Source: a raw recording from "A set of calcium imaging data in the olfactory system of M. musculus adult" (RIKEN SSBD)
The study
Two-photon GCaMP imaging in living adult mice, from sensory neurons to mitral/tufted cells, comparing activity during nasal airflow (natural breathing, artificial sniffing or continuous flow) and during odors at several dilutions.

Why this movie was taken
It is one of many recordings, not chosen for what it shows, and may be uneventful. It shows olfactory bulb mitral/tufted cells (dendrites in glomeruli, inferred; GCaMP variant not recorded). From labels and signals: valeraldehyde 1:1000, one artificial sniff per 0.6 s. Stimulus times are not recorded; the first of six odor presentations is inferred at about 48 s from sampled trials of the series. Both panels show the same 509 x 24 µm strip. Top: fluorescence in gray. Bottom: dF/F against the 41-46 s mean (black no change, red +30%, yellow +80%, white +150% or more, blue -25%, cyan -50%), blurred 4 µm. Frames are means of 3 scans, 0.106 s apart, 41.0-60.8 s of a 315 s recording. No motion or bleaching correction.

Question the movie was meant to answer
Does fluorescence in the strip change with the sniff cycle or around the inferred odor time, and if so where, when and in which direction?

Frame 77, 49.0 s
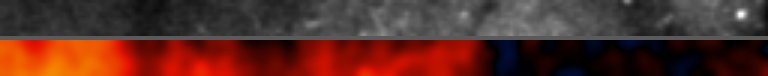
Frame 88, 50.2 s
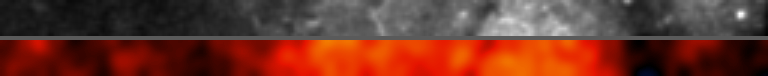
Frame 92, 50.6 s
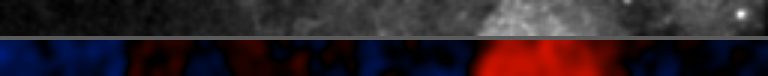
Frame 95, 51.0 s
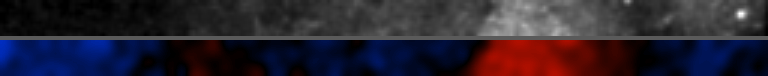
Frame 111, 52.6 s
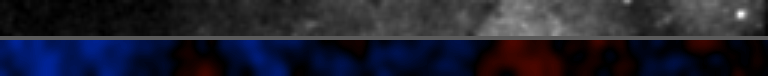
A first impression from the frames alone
The dim neuropil hides a functional border: the outer segment responds first and then dips, while the adjoining inner segment lags and stays slightly raised. Seen: at 49.0 s the outer segment jumps clearly higher than the adjoining segment, with a sharp step that has no obvious anatomical edge in the raw fluorescence. A step at nearly the same place is still visible at 50.0 s. After the odor the outer segment is below baseline at 50.6, 51.0, 51.2, 51.7, 52.6 and 53.9 s, while parts of the inner segment are slightly above baseline in the same frames and again at 53.4 and 58.5 s. The notes call all of this one region with one dip. Inference: at least two glomeruli or subglomerular domains lie here, with opposite aftereffects; recurrence of one border at onset and afterward is hard to get from noise alone. The outer segment exceeding the one nearer the tuft also argues that its response is not just light spilling from the tuft. Weakness: signal is low, so a few percent is near the noise, and faint inner positivity is already visible at 47.1 s.

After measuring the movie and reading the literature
Dim strip end is two neighbouring functional units
In a smell-processing area of a mouse brain, a dim patch that looks like one region splits at a sharp line: in both recordings the tissue on one side began its first response to the odor about 0.06 to 0.1 s earlier and then dipped for a few seconds, while the other side went back to about its resting level.

The dim end of this olfactory-bulb strip is not one region. The planned test over six presentations could not be run, because each supplied clip holds one; everything below rests on two presentations in one strip.

When the odor response begins (frame 77, 49.0 s), the outer 80 µm is up 47% and the tissue beside it 17%. The step is about 10 µm wide and lies at 80 µm with periodic and 87 µm with continuous airflow; it is 3.6 and 7 times the largest step in 72 pre-odor frames. The dip profile splits at 87 and 85 µm. With periodic airflow the pre-odor sniff rhythm is larger outside in 13 of 13 cycles, also in absolute gray units, though it declines more gradually; the continuous movie shows no such rhythm. A faint baseline edge lies at the same place, so the border is not wholly without anatomy. The line is not the dominant split in every response frame: 5 of 13 and 9 of 13.

The outer segment leads the first rise in 2 of 2 movies, by 64-84 and 86-106 ms, at every threshold tried, but not the second rise in either movie. It is not tuft light: at frame 77 its absolute signal exceeds the tuft's.

Afterward the outer segment lies below the inner in 23 of 23 frames in both movies, against 34 and 30 of 72 before odor. It falls to -7.3% and -3.4%; the dip is below all pre-odor cycles in 15 of 17 cycles with periodic but only 4 of 17 with continuous airflow. The inner segment is near baseline, with a marginal 1-2% excess. So one side dips and the other does not; 'opposite aftereffects' is too strong. A mixture of outer and tuft light fits the inner onset but wrongly predicts a dip in 4 of 4 comparisons.

Three-scan averaging and interpolation limit the latency's precision but act equally on both sides of a line perpendicular to the strip; the 4 µm blur can widen the border but not create it. The dF/F sizes depend on an unknown detector offset. The 20-s excerpt hides repeatability and later recovery.

The simplest reading is a glomerulus at the strip's end beside other tissue near the tuft. Glomerular identity, input timing and suppression are inference, and a vessel effect on the dip is not excluded. Glomerulus-specific timing and suppression on mitral/tufted dendrites are known (PMC8059884), as are latency differences between glomeruli (PMC6397951). The source paper was not found. What remains is a clean new case of a known kind, and a reason to measure this region as two.

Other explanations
1. Inner segment is only mixed out-of-focus light from outer and tuft. For: a two-source fit explains 94-97% of its onset course. Against: the same fit predicts a post-odor dip of -2.7 to -6.5 units where +0.2 to +8.6 is seen, in 4 of 4 comparisons, and leaves onset residuals of 20-32 units. As the sole source: about 0.1; as a contribution to the onset: about 0.5.
2. Noise (under 0.02). Against: the step is 3.6 and 7 times the null maximum.
3. Motion or focus (under 0.05). For: a brief shift in the companion at frames 79-80. Against: the border is already present at frame 77 and the spot is stable during the dip. Axial motion was not measured directly.
4. Blood-volume absorption or bleaching causing the dip (about 0.1). For: no second channel. Against: it stops at the border and recovers. A vessel over the outer segment alone is not excluded.
5. Display or offset scaling (under 0.05 for the border). dF/F sizes do depend on an unknown detector offset; gray-panel amplitudes give the same border.

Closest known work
Nearest: PMC8059884 (opened, a check, passages): glutamate signals onto M/T dendrites; glomeruli activated by one odorant differ in onset latency, rise and duration, with adapting and suppressive responses over successive inhalations. Same: glomerulus-specific timing and suppression. Differs: glutamate reporter; no functional border within one dim region in the passages read.
PMC6397951 (opened, checks, passages): juxtaglomerular onset latencies span about 150 ms overall but only several tens of ms within a putative glomerulus. Same: latency set by glomerulus, lead of similar size. Differs: interneurons.
PMC6597857 (opened, a check, passages): artificial-inhalation GCaMP imaging of M/T cells; diverse latencies, some clean-air responses and phasic suppression.
PMC12236928 (opened, a check, passages): early and late glomeruli, then prolonged odor-evoked inhibition.
PMC13116878 (opened, a check, passages): cites airflow responses that vary among glomeruli.
PMC3610170 (opened; no passage matched), not used.
Left as new: only this particular border and the pairing, on one side, of first-rise lead, stronger sniff rhythm and post-odor dip.

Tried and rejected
Noise: same step measure on 72 pre-odor frames per movie, rejected. Motion: bright-spot tracking, rejected for the dip. Tuft spill as source of the outer response: rejected at frame 77. Two-source mixture for the inner segment: fits onset but fails to predict the aftereffect in 4 of 4 comparisons. Brighter inner baseline as the cause of the weaker sniff rhythm: rejected in gray units. Lead on every sniff: rejected. Persistent raised inner state: not established. A check failed in a plotting line and was rerun as a check.

